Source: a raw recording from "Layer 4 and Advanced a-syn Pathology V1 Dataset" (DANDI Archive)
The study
Alpha-synuclein preformed fibrils, which seed Lewy-like aggregates, were injected into mouse primary visual cortex (V1), and neuronal calcium was imaged there in vivo months later, in layer 4 and at an advanced stage of pathology.

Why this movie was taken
It is one of many runs in the advanced-stage set. It shows live Thy1-jRGECO1a mouse 1218, 12 months after injection; the file does not say whether this mouse got fibrils or was a control. The run is labelled DG, read as drifting gratings; stimulus times are not stored. Two-photon imaging of jRGECO1a, a red calcium indicator in excitatory neurons that brightens when they fire; it does not label aggregates. Left: fluorescence, fixed contrast. Right: rise above each pixel's 30th percentile in this clip (dF/F), black 0% to white +29%; fine speckle is noise, embossed edges are tissue motion. The clip lasts 59.6 s (150 frames, about 0.4 s apart), cut from a longer run, raw frames 764-1363 of 1500 taken at 10 Hz. Four raw frames are averaged per frame, then aligned and smoothed in time and space, so brief events are blurred. Scale not recorded. Nobody chose it for its content; it may be uneventful.

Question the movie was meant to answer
What calcium activity, if any, do excitatory neurons in this field show during the run, where and when?

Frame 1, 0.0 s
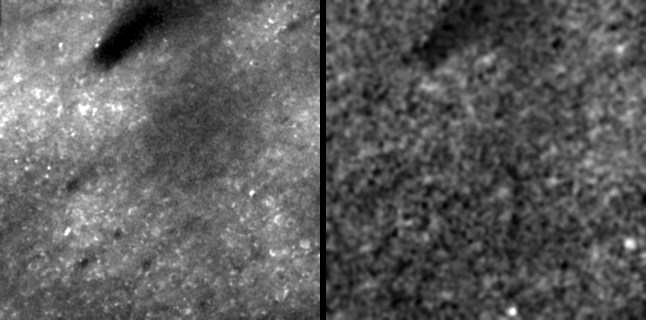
Excitatory neurons of mouse primary visual cortex carry jRGECO1a here, and most of the signal comes from neuropil, the felt of dendrites, axons and boutons around their cell bodies. When a neuron fires, calcium enters through voltage-gated channels, binds the sensor and brightens it; pumps and buffers then clear the calcium over hundreds of milliseconds or more. In V1, many such cells respond selectively to edge orientation and direction, so drifting gratings should drive different subsets in turn. The wider study asks whether alpha-synuclein pathology alters that activity, but this animal's treatment is unknown and aggregates are unlabelled.

The clip opens with the tissue diffusely raised, about 8% above baseline on average and slightly more along the right flank. Calcium in many axons and dendrites at once could produce this, though the field mean alone cannot prove it. Two compact sites, one near the lower right edge and one at the bottom, stand well above even that. The first coincides with a rounded, soma-sized profile, so it is probably a firing cell body; the second could be a small soma or a dendrite cut in cross-section. The dark, elongated gap at the top is probably a blood vessel, which excludes the sensor. The dim central tissue may lie in the shadow of a vessel above. The scattered bright puncta are not elevated in dF/F, so their brightness alone does not indicate firing.

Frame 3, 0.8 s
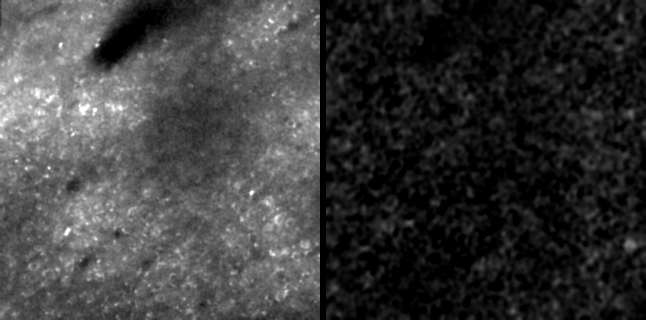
The excitatory network is settling toward baseline: calcium falls across nearly the whole field within 0.8 s, from about 8% to 2% above baseline, and the two active sites decay with it. The site at the bottom disappears, while the soma-sized one near the lower right edge keeps a faint remnant, as expected if that cell has stopped or slowed its firing and pumps are clearing its calcium. Neuropil on the right flank also stays slightly above the rest.

The shared fall could be the end of a population response, with many axons and dendrites losing calcium together. The sensor can follow such a drop, since visual responses in Thy1-jRGECO1a neurons fall by half within 110–180 ms of their last peak (PMC6181368). The bright static puncta keep their contrast, so a general loss of brightness does not explain the fall. Without stimulus times, I cannot tie it to a grating ending.

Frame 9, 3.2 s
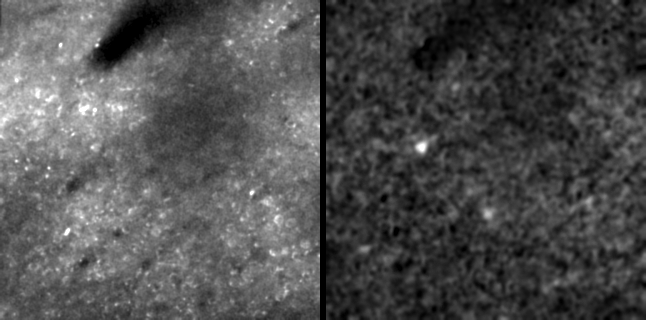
Excitatory neurons fire in sequence, with different small sites active in turn, while calcium climbs again in the surrounding neuropil. The diffuse signal bottoms out near 1.2 s. By 1.6 s, sites near the upper right edge, at lower right and on the left are elevated, and these fade within about a second. A cell below the dim centre then rises from 2.0 s and peaks near 2.8 s, just as another at the left margin of the dim centre switches on; that one is brightest now. Such compact, staggered transients fit separate cells or dendrites responding to different inputs, though spontaneous firing would look the same.

The neuropil rise is slower and strongest on the right, probably summed calcium in many axons and dendrites. Oblique embossing there indicates tissue motion, which may add to it. The soma-sized cell near the lower right edge had not simply decayed, as I suggested: it brightened again around 2.0–2.4 s before fading.

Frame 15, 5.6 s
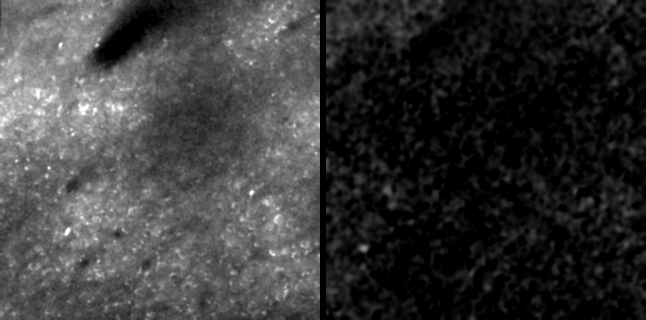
Excitatory neurons fire in a further staggered round, then the network falls almost silent. The cell at the left margin of the dim centre decays from 3.2 s as a site across from it, on the right, lights briefly and a pair at the bottom switches on, one of them at the place active when the clip began. Sites just below the vessel and near the upper right edge follow; the latter peaks around 4.4–4.8 s, when the soma-sized cell near the lower right edge also brightens for the third time. A small site at lower left stays raised from 3.6 to 5.2 s and leaves only a trace now. Because it outlasts most of its neighbours, it probably fires repeatedly rather than once.

Neuropil calcium dips near 4.0 s, recovers by 4.4–4.8 s, then drops across most of the field within 0.8 s. Ending as the compact sites do, this drop could mark the close of shared activity. Static puncta lose only about 1% of their contrast while the field falls about 4%, so a small tissue movement may add to it but is unlikely to be the whole cause. Two such falls do not establish a stimulus rhythm.

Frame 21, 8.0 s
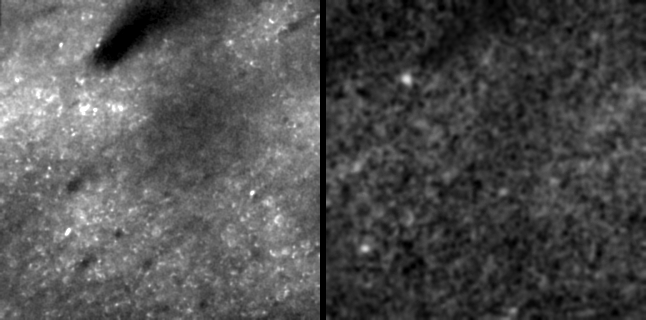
Excitatory neurons restart with a few sparse sites, and a broad rise in calcium across the neuropil follows. From 6.0 to 6.4 s, a site on the left and two on the right below mid-field switch on. The pair near the upper right edge peaks around 6.8 s, and most of these signals fade by 7.2 s. Diffuse signal builds gradually from 6.8 s, then spreads across nearly the whole field by 8.0 s, strongest along the right flank. The compact site beside the vessel's lower end, already active near 4.0 s, switches on again abruptly at 8.0 s, so this cell or dendrite has fired at least twice.

The lower-left site fades by 6.8 s and returns at 7.6–8.0 s, which supports repeated firing. The neuropil rise may be summed input arriving in many axons and dendrites, from a grating or a spontaneous change in cortical state. However, static bright puncta gain about 4% in contrast over the same interval, nearly as much as the tissue gains in brightness, so a small change of focus or brightness probably contributes here.

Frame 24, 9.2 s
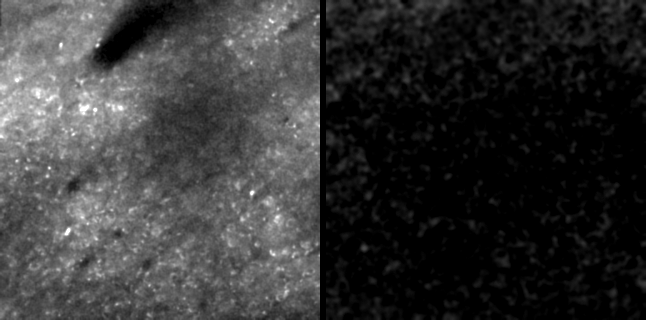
Excitatory neurons finish another brief round of firing as fluorescence drops across nearly the whole field. The site beside the vessel's lower end peaks at 8.4 s, persists at 8.8 s and is gone by 9.2 s, a time course that fits a short burst followed by calcium clearance. A small site on the right flank switches on at 8.4 s and fades with it, while the lower-left site, already declining, leaves only a trace.

The diffuse signal holds through 8.4 s, then collapses within 0.8 s to or below baseline, and troughs near 1.2, 5.6 and 9.2 s hint at a rhythm of about 4 s, too few to tie to gratings. The tissue loses about 6% while static puncta lose about 2% and fine structure stays sharp, so neuropil losing calcium together is the likelier main cause, with a smaller share from focus or brightness. A faint remainder over the vessel at the top does not argue against this, because light from surrounding neuropil spreads into vessel lumens (PMC5519560). The compact transients remain the safer evidence of firing.

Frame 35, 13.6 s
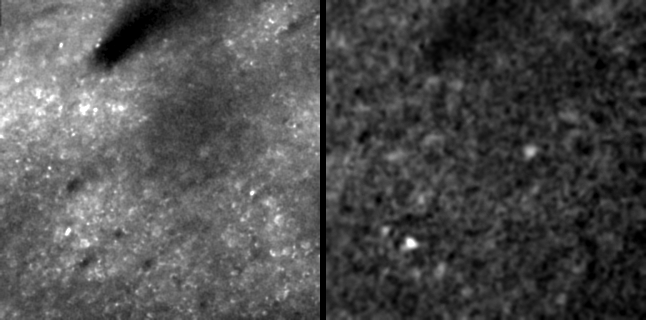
Excitatory neurons run through another staggered round, pause, and restart. By 10.8 s, calcium rises in the lower-left corner, at the left margin, just below and left of the dim centre, and near the upper right edge. The corner site is strongest and brightens in fluorescence too, so it is probably a cell or dendrite firing a burst. It holds through 11.2 s and is gone by 12.0 s, when a site beneath the vessel lights instead. Another close to the top, right of the vessel, peaks at 12.4 s and is the one clear signal left in the near-silence at 12.8 s. New compact sites then appear at lower left and within the dim centre, so some tissue there remains active.

Neuropil signal spreads from the lower field by 11.2 s, collapses by 12.8 s and returns broadly by 13.6 s, sparing much of the sensor-free vessel. That suits summed calcium in neurites, and static puncta hardly change contrast, so a focal shift is not needed to explain it. Troughs now recur every 3–5 s, too loosely to establish a rhythm.

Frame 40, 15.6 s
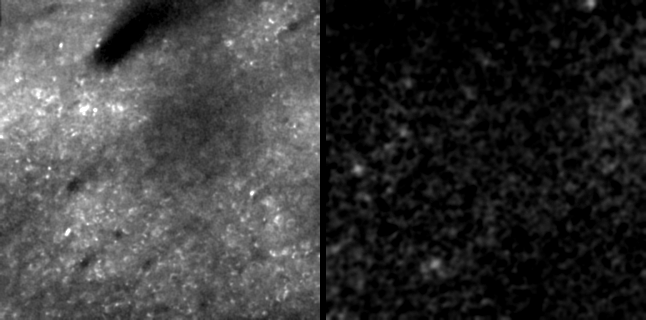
Excitatory neurons keep firing in sequence even as the diffuse signal collapses, so the two can come apart. The lower-left site stays strong through 14.0 s and fades at 14.4 s, while the dim-centre site is already gone. A site near the upper right edge rises from 14.0 s and peaks at 14.4 s. Several sites at lower left then switch on, one peaking around 15.2 s together with another near the left margin. Both are only traces now, consistent with brief bursts followed by calcium clearance. A short oblique streak near the upper right at 14.4–14.8 s could be an active neurite or a motion edge.

The diffuse signal drops mainly between 14.0 and 14.4 s, before these later peaks. This weakens my earlier suggestion that such drops mark the close of shared activity; neuropil decay or a focal shift remains possible. The early fall also makes the 4-s rhythm less convincing.

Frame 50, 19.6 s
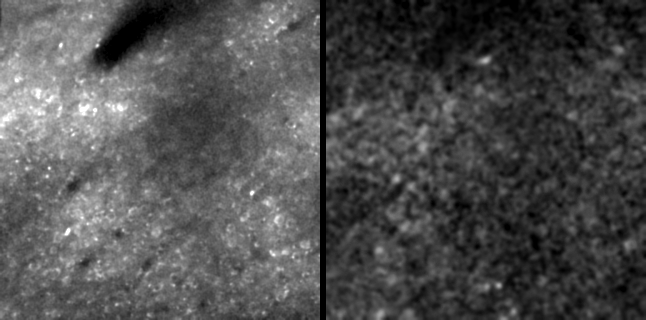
Excitatory neurons fall into their longest quiet spell so far, then calcium rises broadly across the tissue. The last compact sites, two near the upper right, one at the left margin and one at the bottom edge, are active at 16.4 s; by 16.8 s only the bottom one is clear. Diffuse signal sinks to its lowest near 18.4 s, recovers partly by 18.8 s as a site left of the dim centre flashes, and spreads across most of the field by 19.6 s. New compact sites then appear below and to the right of the vessel and at the bottom, probably firing cells or dendrites.

This rise is strongest on the left, whereas earlier ones favoured the right. It spares the sensor-free vessel, as summed calcium in neurites would, though a focal shift could look similar. Adjacent sites raised from 16.8 to 19.6 s flank the small dark profile at left, so they may be motion edges rather than one neuron firing steadily. The long trough further weakens the 4-s rhythm.

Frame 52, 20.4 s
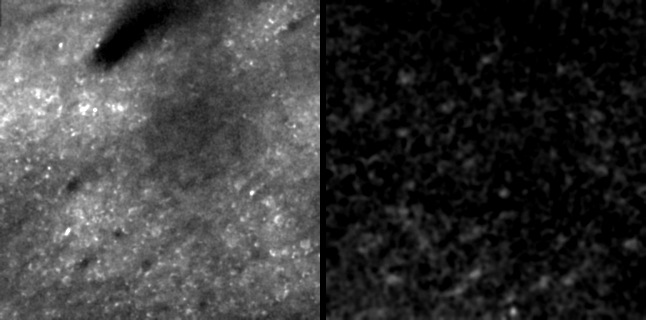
Excitatory neurons add a few brief transients before the diffuse signal collapses. The soma-sized cell near the lower right edge is faint at 19.6 s, brightens clearly by 20.0 s and is only a remnant at 20.4 s. It lies at the same rounded, evenly filled profile that was active at the start, so it is probably one neuron firing again. The site beside the vessel, on its right, holds through 20.0 s and fades, while a small site at the bottom edge, also active at the start, strengthens and remains the clearest active point.

Diffuse signal slips slightly by 20.0 s, then drops steeply across most of the field within 0.4 s. Static puncta keep their contrast and fine structure becomes slightly sharper as it falls, so shared clearance of neuropil calcium is likelier than a focal shift. The lower field stays slightly raised, so the loss is uneven. Of the two sites flanking the dark profile at left, one is gone while the other lingers, so they need not share a source.

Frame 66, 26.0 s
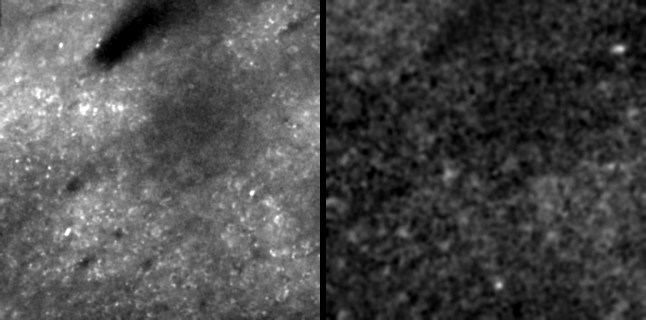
Excitatory neurons pass through two rounds of activity and a deep trough, then restart with two clear transients. After near-silence at 20.8 s, neuropil signal is back by 21.6 s, strongest at mid-field and on the right, together with a site below and right of the vessel's lower end. A cell or dendrite below the dim centre, active earlier near 2.8 s, brightens at 22.0–22.4 s, and all have faded by 23.2 s. A site close to the upper right corner is raised at 24.0 s. At 26.0 s a different site just below it and another just above the bottom edge are brightest, probably through bursts that began within the last 0.8 s; the upper one may be a cell body.

Diffuse signal falls to its lowest so far at 25.2 s, then rebounds across the tissue by 26.0 s, strongest at lower right and upper left and weakest in the vessel. Static puncta hold their contrast and fine structure stays sharp through the trough, so neither dimming nor a focal shift readily explains it, and a shared fall in neuropil calcium is likelier. Rises at 22.0, 24.0 and 26.0 s do not support the suggested 4-s rhythm.

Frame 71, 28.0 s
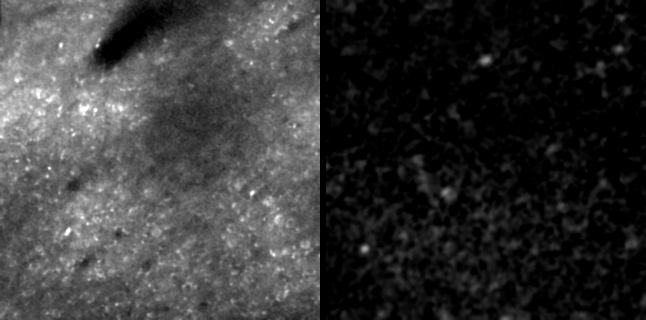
Excitatory neurons fire in the strongest and most synchronous round so far. A pair of adjacent sites near the left margin and another in the lower-left corner switch on by 26.4 s. A cell or dendrite below and left of the dim centre joins by 26.8 s, with several sites at lower left and one on the right. The pair rises and fades together, so it may be neighbouring cells or two parts of one. The corner site brightens in fluorescence again, like the burst near 10.8 s.

By 27.2 s, the soma-sized cell near the lower right edge is probably active again. Most sites fade by 28.0 s, as calcium is cleared, while small ones at lower left and right of the vessel remain.

Diffuse signal falls first at the top and persists through mid-field at 26.8–27.2 s, including a patch beside the central site. This suggests local neuropil activity, though a tilted focal shift could also grade the loss. Overlapping onsets suit shared input, sensory or spontaneous.

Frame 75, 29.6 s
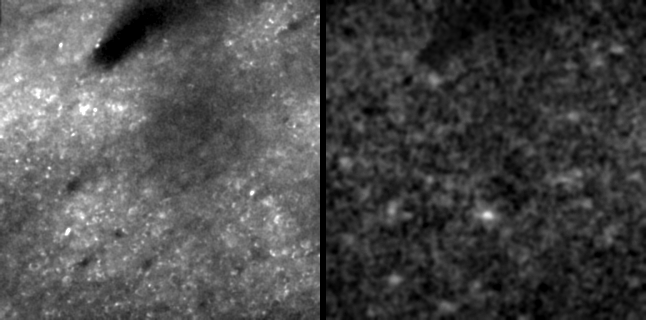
Excitatory neurons fall quiet after the synchronous round, then restart with one cell or dendrite leading a broad rise in calcium. The last sites decay as calcium is cleared: the one below and left of the dim centre is gone by 28.4 s, and those right of the vessel and at lower left by 28.8 s. A faint signal below the dim centre at 28.8 s strengthens by 29.2 s and is the brightest point at 29.6 s. It is the place active near 2.8 and 22.4 s, and its early start, well above its surroundings, suits real firing, probably a burst.

Diffuse signal recovers by 29.2 s and covers most of the field by 29.6 s, sparing the vessel, as summed neuropil calcium would. Weaker sites join at lower left, the left margin, the vessel's lower end and the right flank. Static puncta do not lose contrast in the quiet spell and do not gain it in the rise, so neither a brightness change nor a focal shift explains this swing well.

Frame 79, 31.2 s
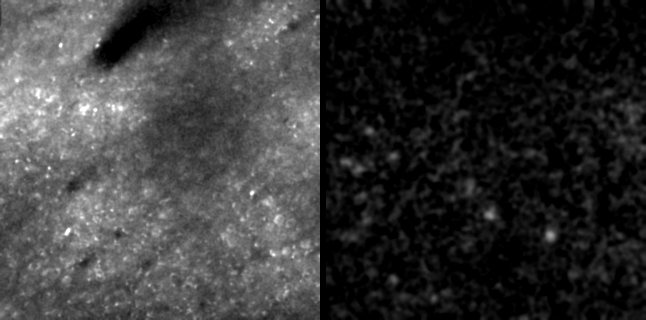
The excitatory neuron or dendrite below the dim centre probably keeps firing while activity around it shifts from cell to cell. Its calcium peaks around 30.4 s, showing in fluorescence too, stays high at 30.8 s and only then declines. The signal stays above half its peak for nearly 2 s, whereas responses of Thy1-jRGECO1a neurons fall by half within 110–180 ms of their last peak (PMC6181368), so repeated spikes are likelier than one brief event, though smoothing lengthens it somewhat. Two sites within and at the lower right of the dim centre brighten by 30.4 s and fade by 31.2 s, while another farther down, a possible cell body, switches on at 30.8 s and is now the strongest. Small sites near the left margin also emerge.

Diffuse signal falls from the top first and is low nearly everywhere by 31.2 s, leaving a faint patch on the right flank. Compact firing and neuropil therefore separate again. Static puncta keep their contrast through this fall, so a focal shift is not needed to explain it.

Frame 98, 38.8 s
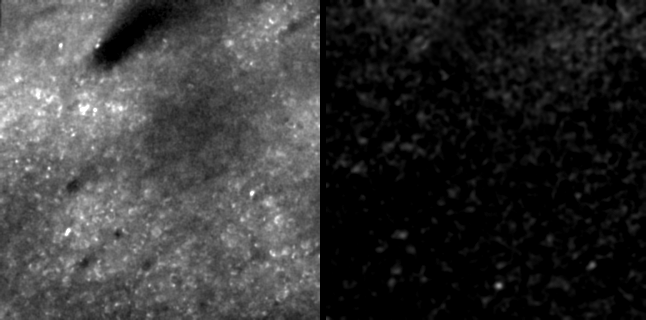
Excitatory neurons hand activity from site to site, fall nearly silent, then recover only partly. A site near the left margin leads at 31.6 s; by 32.4 s one at the bottom edge, active at the start of the clip, is strongest, with others at upper left, the left margin and lower left. By 33.6 s three sites stand out on raised neuropil. Two lie at lower left, one close to the site active at 32.4 s and another farther down, which persists to 34.8 s although the field around it has collapsed. The third matches the cell or dendrite below the dim centre that had been declining, so it probably fires again after its long burst.

At 35.2 s almost nothing exceeds baseline. Static puncta keep full contrast and fine structure is at its sharpest, so a shared fall in neuropil calcium is likelier than dimming or a focal shift. Calcium signal returns broadly by 36.4 s, with a lower-left cluster and two sites near the upper right, and collapses again by 37.6 s. Puncta lose up to 6% of their contrast between 36.4 and 38.4 s, so tissue motion probably distorts this part. At 38.8 s only the top is diffusely raised, while a small site just above the bottom edge is the clearest active point.

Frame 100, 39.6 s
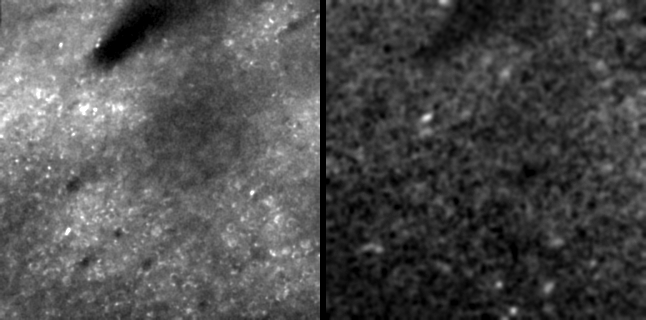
Excitatory neurons restart with a spread-out set of transients as calcium rises broadly in the neuropil. A compact site left of the dim centre, below the vessel's tip, is faint at 39.2 s and strongest at 39.6 s, probably a cell or dendrite starting a burst. Others emerge just right of the vessel, at lower left and at the bottom edge. The small bottom site active at 38.8 s stays raised throughout, so sustained or repeated firing is likely, while its lower-right neighbour fades by 39.6 s, probably through calcium clearance. The active set is therefore changing even as the overall signal grows.

Diffuse signal extends downward from the already raised top and becomes strongest along the right flank, while the sensor-free vessel stays dark. Summed activity in axons and dendrites would spare the vessel this way, but a tilted focal shift could also produce the graded rise. It does not by itself show a travelling wave of firing.

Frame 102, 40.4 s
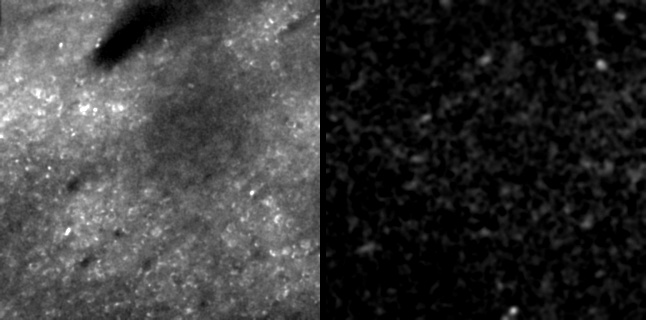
Excitatory neurons again pass activity from site to site while the surrounding calcium signal collapses. The compact site left of the dim centre stays strong through 40.0 s and is only a remnant by 40.4 s, a short transient that fits a brief burst followed by calcium clearance. The lower-left site fades with it, and two small sites just above the bottom edge weaken earlier, while the one at the edge itself stays bright, so that cell or dendrite probably keeps firing.

A site near the upper right edge does the opposite, rising from faint at 39.6 s to one of the brightest points at 40.4 s. A uniform brightness dip could not produce that rise, so local firing is likely.

Diffuse signal slips by 40.0 s, then falls steeply, leaving a weak patch at mid-field and on the right flank. Neuropil clearance may contribute, but the dark profile at left barely changes, so its shape gives no clear support for a focal shift here.

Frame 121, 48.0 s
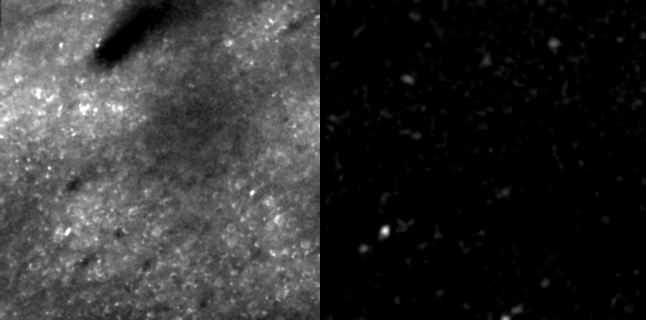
Excitatory neurons pass through a trough, a broad rise in calcium and a spread-out round of firing, then narrow to a few active sites. Almost everything is near baseline at 41.6 s. By 42.8 s neuropil signal fills the middle and lower field, two compact sites stand out at lower left, and the one near the upper right edge is raised again. The diffuse rise reaches the top by 44.0 s, dips, and rises again at 45.2 s as many sites at the left margin, lower left and lower right switch on together. Both have dropped by 46.0 s, when the field is far below baseline. Fine structure is displaced from 45.2 to 46.8 s and static puncta lose 3–5% of their contrast, so tissue motion probably exaggerates this fall. The compact sites vanish while the displacement is greatest, so motion alone is unlikely to have made them.

One lower-left, soma-sized profile is raised at 45.2–45.6 s, returns by 46.8 s, peaks at 47.2 s and is still strong at 48.0 s against an almost silent field. It brightens in fluorescence beside a steady punctum, so it is probably a cell firing repeatedly. A site right of the vessel is also raised at 48.0 s. At the bottom edge one site recurs at 44.0 and 47.2 s, and its neighbour takes over by 48.0 s.

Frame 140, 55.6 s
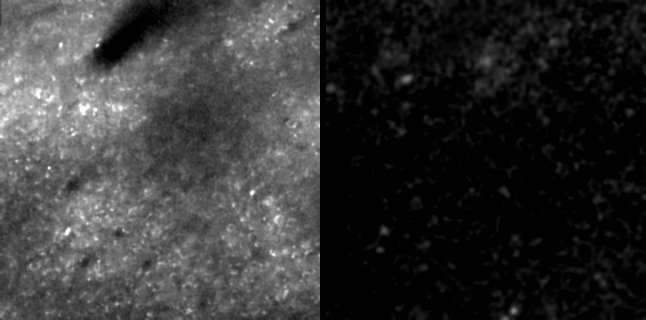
Excitatory neurons drop to near-silence, then restart with many of the same compact sites. At 49.2 s even background speckle disappears, so almost the whole field is below baseline at once. Static puncta nonetheless keep their full contrast and fine structure is at its sharpest, which argues against a brightness dip or focal shift and for a shared fall in neuropil calcium. Slow dimming over the clip also makes later troughs look deeper. Broad signal returns by 50.4 s, with compact activity at the left margin and on the right flank.

The lower-left cell that was active at 48.0 s is raised again from 50.8 s, and at 52.0 s it is the strongest member of a cluster there while the surrounding neuropil is low. A weaker neighbour recurs too, so these cells or dendrites probably fire in repeated bursts. Sites by the vessel's lower end and at the bottom edge also come back.

Neuropil signal fills the middle and lower field at 53.2 s, shifts toward the top by 54.4 s and lingers mainly there at 55.6 s, including a patch right of the vessel. Near 54.8 s a separate lower-left site outlasts the falling neuropil. Puncta barely change, so local input is likelier than a focal shift to produce this gradient.

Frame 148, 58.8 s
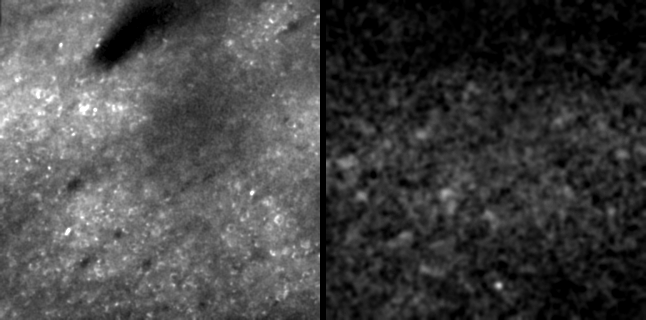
Excitatory neurons pass activity to another set of sites, drop to near-silence, then restart with a broad rise in calcium. The recurring lower-left cell or dendrite and the bottom-edge site are still raised at 56.0 s and gone by 56.8 s, when several sites along the upper right flank and one nearer the lower-left corner appear. This last site, active before near 34 s, peaks around 57.2 s and is almost the only signal left at 57.6 s. It outlasts the field-wide trough, so local firing with slower calcium clearance is likely.

By 58.4 s, a compact site just above the bottom edge is brightest; it is distinct from the edge site and had been active near 26 and 39 s. At 58.8 s others join at the left margin and below and left of the dim centre, where a cell was active before. Diffuse signal fills the middle and lower field but leaves the top low, reversing the 55.6 s gradient. Regional neuropil input could do this; static puncta keep similar contrast in all parts of the field, so there is little sign of a tilted focal shift.

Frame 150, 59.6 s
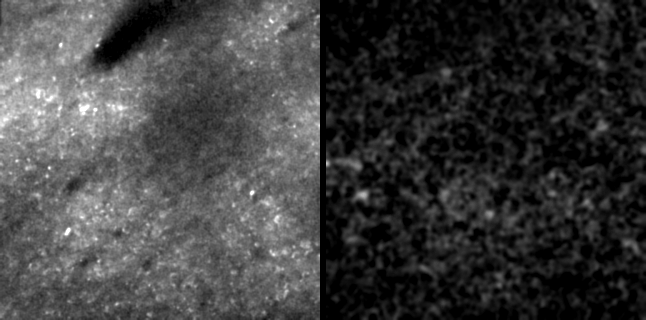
Excitatory neurons end the clip by dropping from a broad calcium rise to a few small active sites. The source just above the bottom edge fades first, already weaker by 59.2 s and nearly gone at 59.6 s, which fits a brief burst followed by calcium clearance. The cell or dendrite below and left of the dim centre holds through 59.2 s, then falls to a remnant. Its smaller neighbour to the right, the cell below the dim centre that fired the long burst near 30 s, and a site near the left margin stay clear as the field darkens, so local calcium probably lingers there. A site on the upper right flank brightens at 59.2 s, then weakens.

Diffuse signal holds through 59.2 s, then falls by about a third, mostly at mid-field and below. Static puncta keep their contrast, so neuropil decay is a likelier cause than a focal shift; the last image is merely grainier because fewer exposures are averaged. The compact, staggered transients remain the better evidence of firing; what drives them, gratings or spontaneous activity, stays unresolved.

